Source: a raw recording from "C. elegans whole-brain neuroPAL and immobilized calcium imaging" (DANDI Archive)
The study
A multi-lab collection used to ask how neuron positions vary between animals and whether neurons can be identified automatically in whole-brain imaging. About 30-50% of neuron centers per dataset carry names, assigned using NeuroPAL multicolour labels imaged separately and not shown here.

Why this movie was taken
It is one of several unstimulated recordings. A young adult (strain OH16230) is immobilized in a microfluidic chip, nose toward the left; no stimulus is logged. Grey spots are neuronal nuclei with GCaMP, brighter when calcium is higher. Spinning-disk confocal, about one volume a second; 200 frames, 0-191.3 s (volumes 701-900 of 1500, a stretch chosen using activity in the authors' traces, so not necessarily typical). Maximum projection of 12 planes 2.5 µm apart, so nuclei at different depths can overlap; 0.321 µm per pixel, no scale bar. Cropped, lightly smoothed, fixed contrast, gamma 0.7; motion and bleaching uncorrected; view possibly rotated or mirrored. Author-named positions at mid-clip (% from left, % from top): AQR (66, 62), AVAL (38, 46), AVDL (48, 52), OLLL (25, 36), RMDL (37, 48), RMED (31, 30), RMEL (31, 40), RMEV (39, 56), URXR (40, 32).

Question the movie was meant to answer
Without a stimulus, which head nuclei, if any, change brightness, when, and do any change together or oppositely?

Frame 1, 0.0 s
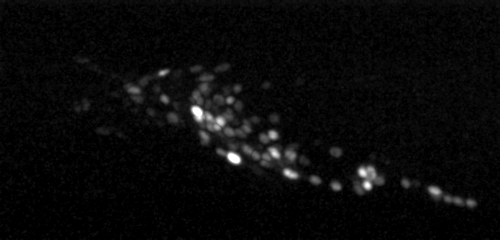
The head nervous system of a young adult C. elegans is held still in a chip with no logged stimulus, so any activity reflects internal dynamics or unrecorded input. Sensory, inter- and motor neurons exchange signals mainly in the nerve ring neuropil, which is unlabelled here. Their nuclei carry GCaMP, which brightens as depolarization raises calcium; nuclear calcium follows over seconds, so single fast events are blurred.

Anterior sensory and motor nuclei (OLLL, RMED, RMEL) lie toward the nose, the ganglia around the nerve ring crowd behind them, and a ventral chain with a compact cluster, probably the retrovesicular ganglion, trails posteriorly. RMED above RMEV indicates that ventral is downward.

Activity or reporter level is already uneven: most nuclei are dim to intermediate, while two are at or near display saturation. One, at the front of the dense ganglia, fits AVAL's annotated position, although RMDL lies close enough to overlap; the other is an unnamed ventral nucleus. In other worms, high AVA accompanies the reversal command state, also seen as fictive commands under immobilization, so the network may be in that state. One frame cannot separate high calcium from strong GCaMP expression. The recording will test which nuclei change, and whether any rise together or in opposition.

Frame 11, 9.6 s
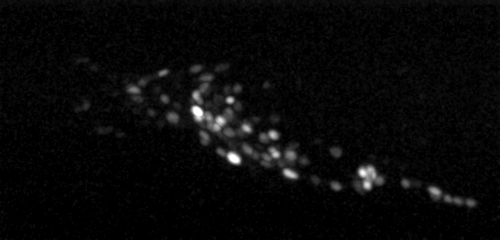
A set of neurons begins to switch on together while the reversal-associated neurons are still high. Three nuclei of the head ganglia stay dim through 7.7 s and rise by 9.6 s: one in the middle of the dense ganglia, which more than triples, a dorsal one beside URXR and, more weakly, the cell anterodorsal to the first. Their near-common start suggests shared drive, and their neighbours keep their places, which argues against a movement artefact. The central cell best fits AVDL, although a dim nucleus lies beside it.

From known wiring, AVD excites the reversal command neuron AVA. The likely AVAL is already saturated here and its unsaturated rim shows no rise, so AVDL neither started that high signal nor visibly adds to it.

Other neurons lose calcium. RMED, RMEL and the two ventral-chain nuclei ahead of the posterior cluster fade gradually from the start, before AVDL's group rises. A bright nucleus in the rear ventral part of the ganglia loses about a third of its signal between 7.7 and 9.6 s, just as that group turns on. The crossing hints at opposition, but one event cannot show it. The nucleus just dorsal to AVAL pulses independently, high near 2 s, lower near 6 s and bright again at 9.6 s.

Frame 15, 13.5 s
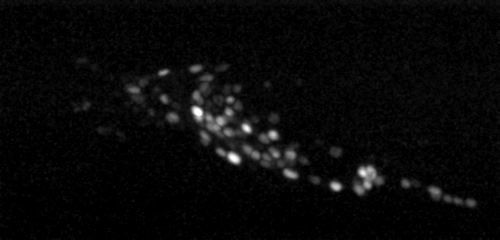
The network starts to leave its high-AVA condition, as one group gains calcium and the other loses it. AVDL, the likely identity of the central cell that switched on, keeps brightening, and so do the cell anterodorsal to it and the nucleus beside URXR. In the ventral chain, the nucleus just ahead of the posterior cluster climbs steadily from 9.6 s to more than double by 13.5 s. A dim nucleus at the cluster's front edge follows from about 12.5 s, and one in the ventral part of the dense ganglia rises too. This staggered recruitment suggests shared drive reaching cells with different delays.

The likely AVAL still looks saturated, but its unsaturated rim loses about a quarter of its signal, so its calcium is probably falling already. The large bright ventral nucleus, the one just behind the dense ganglia, a cell within the posterior cluster, the rear ventral nucleus and a small bright dorsal nucleus all fade over the same seconds. A-type motor neurons driven by AVD and AVA would not be expected to rise now, so the rising ventral cells more likely belong to a competing, perhaps forward-associated, group, though they are unnamed.

Opposing changes exclude a whole-field brightness shift. AQR, an oxygen-sensing neuron in other work, holds steady, giving no sign that it drives the change.

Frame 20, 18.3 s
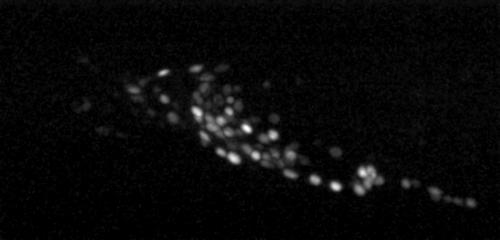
The network continues its exit from the high-AVA condition, and the recruitment reaches the RME motor neurons and another chain neuron. RMED and RMEL climb steadily, by roughly a third and a quarter between 13.5 and 18.3 s, and RMEV follows. RME and AVA activities are anticorrelated, and RME is associated with forward movement, in restrained NeuroPAL worms (PMC13661047), so this fits a reversal-to-forward transition of the fictive motor command.

In the ventral chain, the dim nucleus one place ahead of the one that climbed earlier brightens steeply from 13.5 s and is still rising at 18.3 s, about four seconds behind its neighbour. The sustained ramp fits maintained depolarization better than one brief event. A small nucleus in the ventral part of the dense ganglia also brightens, less smoothly. The nucleus just anterior to the newly active chain cell fades, as part of the falling group rather than as evidence that these neighbours inhibit each other.

The likely AVAL drops out of saturation after about 15 s, and its rim has by then lost around half of its signal, so display saturation has hidden part of the fall. The nucleus just dorsal to it loses its earlier pulse. AVDL remains bright, so bleaching alone is unlikely and its activity is opposed to AVAL's, although overlap with RMDL leaves the fading cell uncertain.

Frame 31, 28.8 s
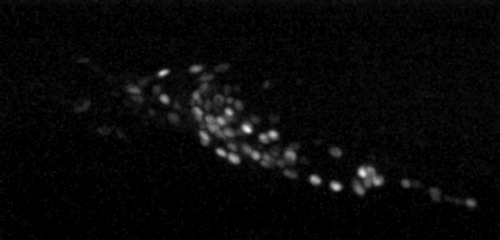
The network is moving further from its earlier high-AVA condition. The likely AVAL falls to intermediate brightness, while the large unnamed ventral nucleus that started similarly bright declines over the same seconds. Their falls show that reporter expression alone did not set their initial brightness, and could reflect shared loss of excitation. RMEL rises by about a quarter and RMED and RMEV creep up, and a nucleus at OLLL's annotated position fades, so the change extends to named anterior cells. In other work, falling AVA accompanies the end of a reversal command, so this state is probably winding down. AVDL stays bright.

Opposing changes argue against bleaching or a general dimming. The nucleus just anterior to the bright one behind AVDL rises gradually, while a dim one dorsal to this pair fades. The nucleus dorsal to AVAL pulses again around 22–23 s, then partly subsides. AQR gains a little signal after about 20 s, too slowly to look like a trigger.

Ventrally, the recently recruited chain nucleus stays active as its anterior neighbour keeps fading. In the posterior cluster, the front-edge cell loses its earlier gain and a rear cell brightens late, so ventral neurons do not follow one common signal.

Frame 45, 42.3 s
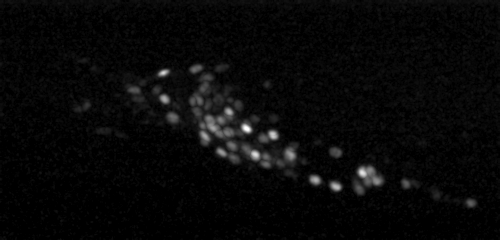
The network completes much of its slide out of the high-AVA condition and settles into an opposing, probably forward-like, state. The likely AVAL sinks from intermediate to dim, and the large ventral nucleus keeps falling alongside it, which strengthens the case for shared loss of drive. The nucleus just dorsal to AVAL also pulses near 31 s and fades. AVDL remains near saturation, so AVD activity, if that identity is right, is not enough here to hold AVAL up.

RMED, RMEL and RMEV now sit on a high plateau, the first two about twice as bright as at their low near 8 s. Because RME activity accompanies forward movement in other work (PMC13661047), this supports a forward command, though an immobilized worm gives no behaviour to confirm it. An unnamed nucleus anterior to the dense ganglia rises later, from about 37 s, and another in their ventral part climbs slowly.

One ventral-ganglion neuron instead pulses, bright around 34–36 s, lower from 37.5 s to about 40 s and up again at 42.3 s, probably through intermittent input. Behind AVDL, the anterior cell of the pair loses its earlier gain while its partner stays bright.

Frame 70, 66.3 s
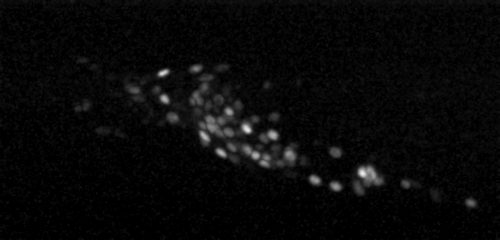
The network stays in its low-AVA condition, with added brief, local events rather than a coordinated return to the earlier state. The likely AVAL dims a little further and remains low, while AVDL stays near saturation and the RMEs hold their high plateau, as expected if a forward-like command persists.

Just dorsal to AVAL, one nucleus pulses twice, peaking near 52 s and again near 61 s. A larger, more posterior nucleus rises over similar seconds and partly subsides, so the two may share input, though overlapping transients cannot show that.

In the posterior cluster, the front-edge cell, recruited during the earlier switch, turns on within about two seconds near 52–54 s and then decays. Neither the state nor AVDL changes, so this cell also receives input of its own. A rear cell of the same cluster peaks near 48–50 s and declines.

The pulsing ventral-ganglion neuron peaks near 47 s, then falls to an intermediate level. Its anterior neighbour stays flat, while cells just behind it brighten gradually and a dim nucleus further back appears by 58.6 s, which fits activity shifting among local neurons. The faint cell dorsal to the pair behind AVDL recovers late. AQR shows no clear event, giving no sign of AQR drive.

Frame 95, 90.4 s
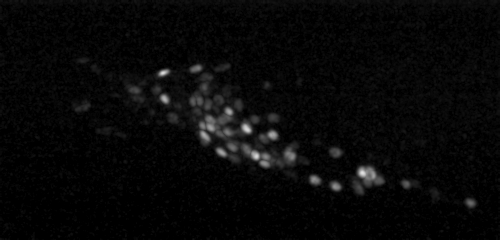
The network remains in its low-AVA condition with AVDL still strongly active and the RMEs still on their high plateau, while ventral motor or interneurons trade activity locally. In the ventral chain, the neuron recruited near 17 s loses calcium from about 70 s to a low around 79–83 s, then recovers by 90.4 s. Its posterior neighbour does the reverse, brightening by 79 s, staying high until about 83 s and then easing. This full exchange and return rules out bleaching, and fits opposing inputs better than shared drive. Direct inhibition between them is unproven, and both are unnamed.

The pulsing ventral-ganglion neuron brightens again near 70, 79 and 90 s, with lower levels between. Recurrence without a logged stimulus suggests intermittent network input or intrinsic excitability. The nucleus just dorsal to AVAL pulses once near 76 s, out of step with it, so the two pulsing cells do not share one rhythm.

The unnamed neuron anterior to the dense ganglia, which rose as AVA fell, fades gradually from about 70 s to 90 s. AVAL does not visibly recover, so this neuron is not a simple mirror of AVA.

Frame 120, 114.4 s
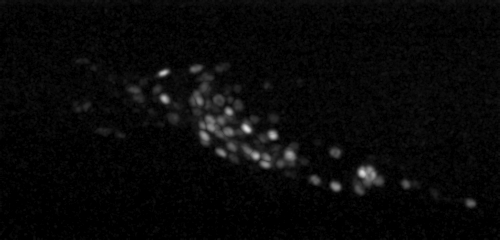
The network stays in its low-AVA condition with AVDL still near saturation and the RMEs high, and ventral neurons keep changing locally. In the ventral chain, both neurons lose calcium together until about 98 s. The posterior one then climbs to a peak near 108 s in step with the cell at the front edge of the posterior cluster, which switches on sharply at 102–104 s and decays. The anterior chain neuron recovers only partly, rising and falling with its neighbour after 104 s. This is not a second clear exchange, so the opposition seen around 80 s is not a fixed relation between the two cells.

The pulsing ventral-ganglion neuron is high at 90–94 s, low at 98.1 s, high near 102 s, low at 106.7 s and high again at 110.6 s. Repeated pulses about 8–9 s apart make intrinsic excitability or recurrent input plausible. Its immediate anterior neighbour stays flat, so no alternation between the two is seen.

At the front of the dense ganglia, dorsal to the likely AVAL, the pulsing nucleus there flares at 98.1 s and subsides by 106.7 s without AVAL recovering. The faint cell dorsal to the pair behind AVDL fades again. AQR holds steady.

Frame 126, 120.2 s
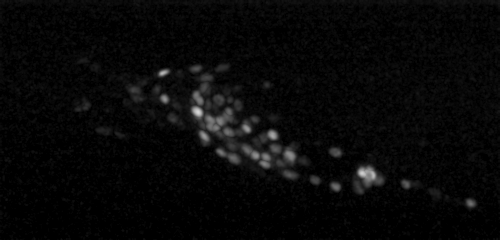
The low-AVA condition ends abruptly: the likely AVAL is barely visible at 117.3 s, intermediate by 119.2 s and among the brightest nuclei at 120.2 s. This rise takes about two seconds, against many seconds for its earlier fall, and fits fast entry into a fictive reversal-like state, though RMDL remains a possible overlap.

The switch is coordinated. A dim nucleus in the rear ventral part of the dense ganglia rises first, from about 116–117 s, while the pulsing nucleus dorsal to AVAL peaks near 117 s. Two ventral nuclei follow AVAL, the more anterior being the large one that fell with it earlier, supporting shared drive. Meanwhile the assigned AVDL drops from near saturation to intermediate, starting at about 118 s, the nucleus anterodorsal to it fades, and RMED and RMEL each lose roughly a quarter of their signal. These opposing changes suggest competing populations, probably coupled by inhibition.

AVDL's opposition to AVAL is unexpected for a reversal-promoting neuron. In freely moving worms AVD follows neither the forward nor the reversal cluster closely (PMC12768384), so the active nucleus could be a forward-associated neighbour. AQR holds steady.

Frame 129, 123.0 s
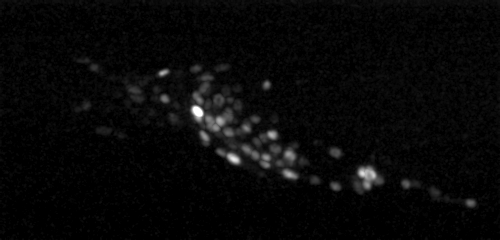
The network consolidates its switch into the high-AVA state. The likely AVAL reaches display saturation by about 121–122 s, so any further rise is hidden. The two ventral nuclei recruited behind it keep climbing to 123.0 s, the more anterior most strongly. Their slower ramps fit sustained drive from the same command state, or simply slower calcium build-up, and cannot establish who excites whom.

Recruitment also spreads outside the main ganglia. A ventral cell of the posterior cluster and a dim nucleus behind that cluster brighten gradually. At 123.0 s two distant nuclei jump in the same volume, an isolated dorsal one and a faint one far toward the nose, about four seconds after AVAL began to rise. Their coincidence suggests a common signal released at the switch, though so far it rests on one volume.

The opposing group keeps losing calcium: the assigned AVDL and RMEL dim further, as do both ventral-chain nuclei ahead of the posterior cluster. RMED is down by about a quarter since 117 s. RME activity accompanies forward movement and opposes AVA in other work (PMC13661047), so this supports a forward-to-reversal transition.

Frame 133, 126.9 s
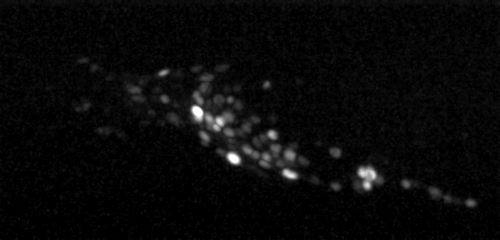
The network deepens the high-AVA state, and the slower members of both groups catch up. With the likely AVAL held at display saturation, the two ventral nuclei recruited behind it keep loading calcium: the more anterior saturates by about 125 s and the posterior one approaches saturation. Behind the posterior cluster, one nucleus keeps brightening and a fainter neighbour emerges gradually, while a ventral cell inside the cluster also rises. These could be A-type motor neurons driven by AVA, but they are unnamed.

The opposing group continues to fall. The assigned AVDL and its anterodorsal neighbour fade further, as do the two chain nuclei ahead of the cluster and a small cell just anterior to the brightest ventral nucleus. All three RMEs keep dimming together, strengthening the forward-to-reversal interpretation; simultaneous rises argue against bleaching.

The isolated dorsal nucleus and the faint one toward the nose stay visible after their shared jump but ease steadily, suggesting a transient response at the switch rather than sustained recruitment. AQR holds steady.

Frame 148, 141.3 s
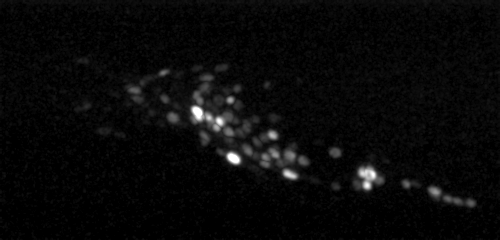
The network holds its high-AVA state while motor recruitment extends posteriorly, apart from one brief failed bid by the opposing group. The likely AVAL and its two ventral partners stay at or near display saturation. Behind the posterior cluster, the nucleus already rising brightens further, its rear neighbour strengthens, and another emerges beyond it by about 138 s. This staggered build-up fits ventral-cord motor neurons under sustained reversal drive, though they are unnamed.

At 132.7–136 s the assigned AVDL flares severalfold and subsides by 141.3 s. The nucleus beside URXR and smaller members of its group flare with it, and the posterior ventral partner dips slightly, so the opposing group tried and failed to turn on as a set; it was not AVDL alone. The chain nuclei did not join.

RMED, RMEL and RMEV all dim further across the interval, RMED by about a third, strengthening the reversal reading. The isolated dorsal nucleus decays, as expected of a transient at the switch. Two dorsal nuclei in the dense ganglia brighten by 131.7 s and stay up. The nucleus anterior to the ganglia, which rose earlier as AVA fell, now rises with AVAL high, further evidence against a mirror relationship. AQR holds steady.

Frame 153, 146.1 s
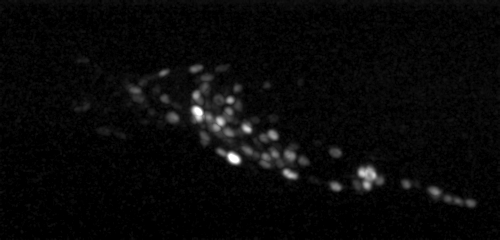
The group silenced at the switch comes back on as the high-AVA state begins to loosen, so the network is probably starting a reversal-to-forward transition. The assigned AVDL climbs from dim at about 143 s to bright by 146.1 s. A ventral-chain nucleus just ahead of the posterior cluster, faint until 144.2 s, climbs steadily from 145.2 s. AVDL's anterodorsal neighbour, the dorsal nucleus beside URXR and the small cell anterior to the brightest ventral nucleus recover over the same seconds. This near-synchronous return of cells that fell together, in the order they were recruited near 9–13 s, strengthens the case for shared control.

The likely AVAL still looks almost saturated, but its unsaturated rim begins to fall at about 144 s, in step with AVDL's rise, and is down by about a fifth at 146.1 s. Its posterior ventral partner and a ventral cluster cell ease too, while the anterior ventral partner stays saturated. Both groups are therefore briefly high, because AVA's calcium falls over several seconds while the other group rises quickly. The nucleus just dorsal to AVAL also pulses. RMED, RMEL and RMEV have not yet recovered, so a forward command remains unproven.

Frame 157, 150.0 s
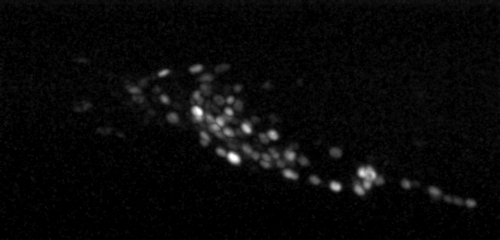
The network moves further into its probable reversal-to-forward transition, with the returning group recruited in sequence. In the ventral chain, the nucleus nearest the posterior cluster brightens until about 148–149 s. Its anterior neighbour, the cell first recruited near 17 s, then climbs from barely visible to intermediate by 150.0 s. A cell at the cluster's front ventral edge rises in parallel. The two chain nuclei traded activity near 80 s but now increase together, so any opposition between them depends on network state.

RMED, RMEL and RMEV each recover by about half, mostly after 148 s, several seconds behind AVDL. As in the first exit, the RMEs follow the faster cells, which supports renewed forward drive. The assigned AVDL stays bright.

The high-AVA group is losing calcium. The posterior ventral partner and several nuclei behind the cluster fade, as expected if reversal motor drive is withdrawn, although these cells are unnamed. The likely AVAL and its anterior ventral partner are still among the brightest nuclei, but their unsaturated rims show a clear fall, AVAL's by about half of its rise at 150.0 s. The exit is therefore slower than the two-second entry, yet well under way.

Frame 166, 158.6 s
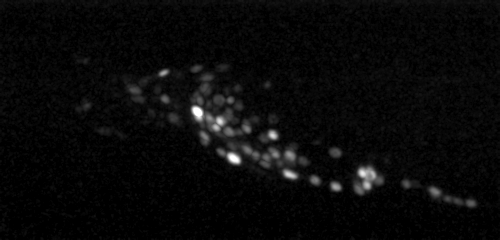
The network aborts its probable reversal-to-forward transition and returns to the high-AVA state. The likely AVAL keeps falling until about 154–155 s, its rim by then having lost well over half of its rise, then turns up by 155.7 s and reaches display saturation by 157.7 s. Its anterior ventral partner dips and recovers with it, and the posterior partner doubles between 155.7 and 158.6 s. A nucleus behind the posterior cluster and a ventral cluster cell also recover, which fits renewed reversal drive.

The returning group loses calcium again. The assigned AVDL starts to fall by about 152 s, some three seconds before AVAL rebounds, and its anterodorsal neighbour fades from about 150 s. The dorsal nucleus beside URXR, the small cell anterior to the brightest ventral nucleus, the chain nucleus nearest the posterior cluster and the cluster's front ventral cell weaken later. Withdrawal of competing inhibition may therefore have released AVA, although slow calcium signals cannot prove that order.

RMED, RMEL and RMEV keep rising until about 154 s, RMED to twice its low near 145 s, and then fall as AVA recovers. The RMEs thus mark both the attempted forward transition and its failure.

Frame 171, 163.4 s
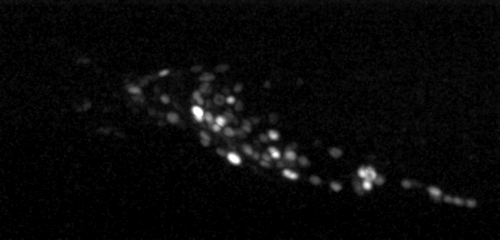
The network settles back into its high-AVA state, with the members that lag AVA still accumulating calcium, much as after the first switch. The likely AVAL and its anterior ventral partner remain at display saturation, so any further rise is hidden. A nucleus in the rear ventral part of the dense ganglia more than doubles and is bright by 162.5 s; it lies just ventral to the early riser of the first switch but is a different cell, and here it comes up after AVA. The nucleus anterior to the ganglia and one at OLLL's annotated position also rise alongside AVA, as do a ventral cell of the posterior cluster and, more modestly, nuclei behind it, which fits renewed drive to reversal motor neurons.

The competing group keeps losing calcium: the assigned AVDL, both chain nuclei ahead of the cluster and the cluster's front ventral cell fade. The RMEs fall with them, RMED and RMEV by about a fifth to a quarter, which supports withdrawal of forward drive.

A small dorsal nucleus in the dense ganglia brightens steadily to 163.4 s, well after AVA's rebound, so it probably follows the state rather than starting it.

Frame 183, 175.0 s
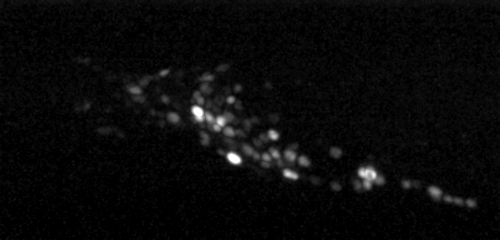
The network keeps its high-AVA state, but some cells recruited with it lose activity, so membership changes within one command state. The likely AVAL and its anterior ventral partner stay at display saturation, and their unsaturated rims are also steady, so AVA itself shows no decline. The rear ventral nucleus of the dense ganglia, still bright near 165 s, falls steadily to intermediate by about 171–175 s. The ventral cell of the posterior cluster fades mainly after 167 s, and the small dorsal nucleus also dims. Their peak was therefore transient; adaptation or waning input could explain it.

The competing group goes quieter still: the assigned AVDL dims, the more anterior chain nucleus becomes barely visible and its posterior neighbour weakens. RMED, RMEL and RMEV keep falling together, by about a third, consistent with forward drive remaining withdrawn.

A nucleus at the rear edge of the ganglia instead brightens gradually, nearly doubling, and AQR holds steady, arguing against general bleaching. Most nuclei behind the cluster remain active, fitting persistent reversal motor drive.

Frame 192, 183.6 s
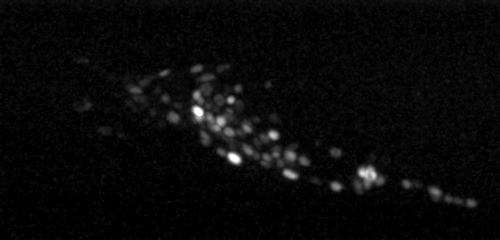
The group opposed to the high-AVA state switches back on and AVA starts to fall, as near 9 s and 145 s, so the network is probably attempting another reversal-to-forward transition. Little changes until about 180 s. The assigned AVDL, the chain nucleus nearest the posterior cluster and the small cell anterior to the brightest ventral nucleus then brighten by 182.6 s and continue to 183.6 s. This third joint return strengthens the case for shared control, or for common release from inhibition.

A dorsal nucleus beside URXR emerges over the same seconds, and the nucleus just dorsal to AVAL pulses too. A round nucleus posterior to that one rises earlier, from about 177 s, peaks near 181 s and fades, but nothing shows that it triggers the switch.

The likely AVAL and its anterior ventral partner still look saturated, but their unsaturated rims begin to decline at about 181–182 s, AVAL's by roughly a quarter at 183.6 s, and the posterior ventral partner dims as well. The more anterior chain nucleus stays dim and the RMEs show no clear recovery, so forward drive is not yet established; the previous attempt was aborted. AQR holds steady.

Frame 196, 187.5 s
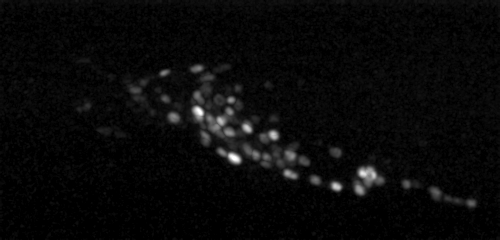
The network moves further into its latest probable reversal-to-forward transition, recruiting the returning group in the same order as near 10–17 s and near 150 s. The chain nucleus nearest the posterior cluster strengthens until about 185.5 s; its anterior neighbour, barely visible at 184.6 s, then climbs to intermediate by 187.5 s. The cluster's front ventral cell rises just before it, and the assigned AVDL becomes bright. A third run through this staggered order suggests a reproducible circuit sequence, although differing calcium kinetics could also produce the lag.

The high-AVA group is losing calcium. The posterior ventral partner and several nuclei behind the cluster dim, as expected if reversal motor drive is withdrawn. The likely AVAL drops below saturation, its rim having lost nearly half of its rise, and the anterior ventral partner, whose centre is still near saturation, fades at its rim too. The small bright dorsal nucleus in the dense ganglia also fades.

RMED, RMEL and RMEV recover by about a third to a half, later than AVDL, supporting returning forward drive. Because the second exit reached a similar point before AVA rebounded, this transition is not yet secure.

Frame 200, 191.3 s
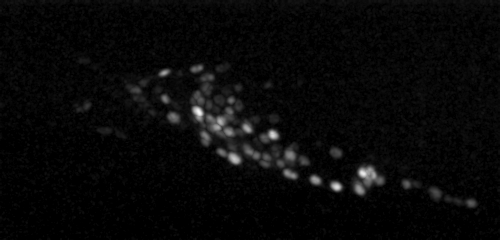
The network is still moving out of the high-AVA state as the recording ends, but the exit is incomplete. In the ventral chain, the more anterior nucleus keeps brightening from intermediate to bright, while its posterior neighbour stays high. RMED, RMEL and RMEV keep rising, RMED to about twice its low near 182 s, giving firmer support for returning forward drive.

The anterior ventral partner, nearly saturated at 187.5 s, now drops clearly below saturation, and the likely AVAL, though among the brightest nuclei, has lost more than half of its rise by its rim. A nucleus behind the posterior cluster and the small dorsal nucleus also fade, as expected if reversal drive is being withdrawn.

However, the assigned AVDL dims by 190.3–191.3 s. Its fall preceded AVA's rebound in the aborted attempt, so another abort is possible; two volumes cannot decide. Across the recording, unstimulated neurons form two largely opposing groups, with the RMEs among those opposed to AVA, plus a few independent members. This is consistent with internally generated command states, though unlogged inputs and uncertain identities remain.

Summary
The immobilized worm's head neurons alternate between two largely opposing groups, resembling fictive reversal and forward command states known from other work. Nuclear GCaMP reports the calcium, filtered over seconds.

At 0 s the likely AVAL, two ventral partners and nuclei behind the posterior cluster are high. From about 8–9 s a group including the nucleus assigned to AVDL switches on, and AVAL starts to fall within a second or two, hidden at first by display saturation. Two ventral-chain neurons and then RMED, RMEL and RMEV rise over the next seconds. In the low-AVA state that follows, this group stays high while single neurons pulse or trade activity.

At about 117–120 s AVAL switches on in about two seconds. Its partners follow, nuclei behind the cluster rise later, and the opposing group, RMEs included, falls. That group flares briefly near 134 s, returns near 144 s, and fails when AVA rebounds at 155–158 s. A third exit begins near 181 s and is incomplete at 191 s.

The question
Largely answered for these 191 s. Without a logged stimulus, many head nuclei clearly change. The likely AVAL, its ventral partners and several nuclei behind the cluster are high at 0 s, low at 42.3 s and high again by 158.6 s. A nucleus at OLLL's annotated position follows them more weakly and later.

The assigned AVDL, the chain neurons and all three named RMEs oppose them. The RMEs are the clearest named opponents: their signals run almost inversely to AVAL's (correlations about -0.9), as reported for restrained NeuroPAL worms (PMC13661047) and as RMEL does in another worm of this collection. AQR drifts slowly and shows no event at the switches. One nucleus just dorsal to AVAL pulses irregularly in both states; a ventral-ganglion neuron pulses strongly only when AVA is low. Opposing changes rule out bleaching as the main cause. Saturation, overlap, few names and only one full AVA onset leave exact timing, identities and causation unresolved.

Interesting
All three exits follow one order: the AVDL-assigned group rises as AVA begins to fall, then the posterior chain neuron, then the anterior chain neuron and a front cell of the posterior cluster, with the RMEs climbing late. Confidence is fairly high for the order, low for the cause, since calcium kinetics may differ between cells. In another worm of this collection the named RIVL and SMDVL also come on as AVA falls, before RMEL recovers, so some fast cells here could be turn-related. NeuroPAL names for them would decide.

Exit from the high-AVA state takes many seconds and can be reversed, unlike its two-second onset. The assigned AVDL fell about three seconds before AVA rebounded near 155 s, so the opposing group may have to hold AVA down to complete an exit. Confidence is moderate for the asymmetry, low for the mechanism, which rests on one abort. Silencing the opposing cells during an exit would test it.

The two chain neurons exchange activity between about 65 and 90 s, yet rise together at every exit and drift together near 105–115 s. Their coupling probably depends on network state. Confidence is modest, from one clear exchange; cross-correlation over the full recording would test it.

The nucleus assigned to AVDL mostly opposes AVAL. AVD follows neither command cluster closely in freely moving worms (PMC12768384), so this may be a misassigned forward- or turn-associated neighbour, or AVD may behave differently here. The opposition is fairly certain, the explanation is not. Rechecking its NeuroPAL colours in single planes, or using an AVD-specific calcium reporter, would decide.

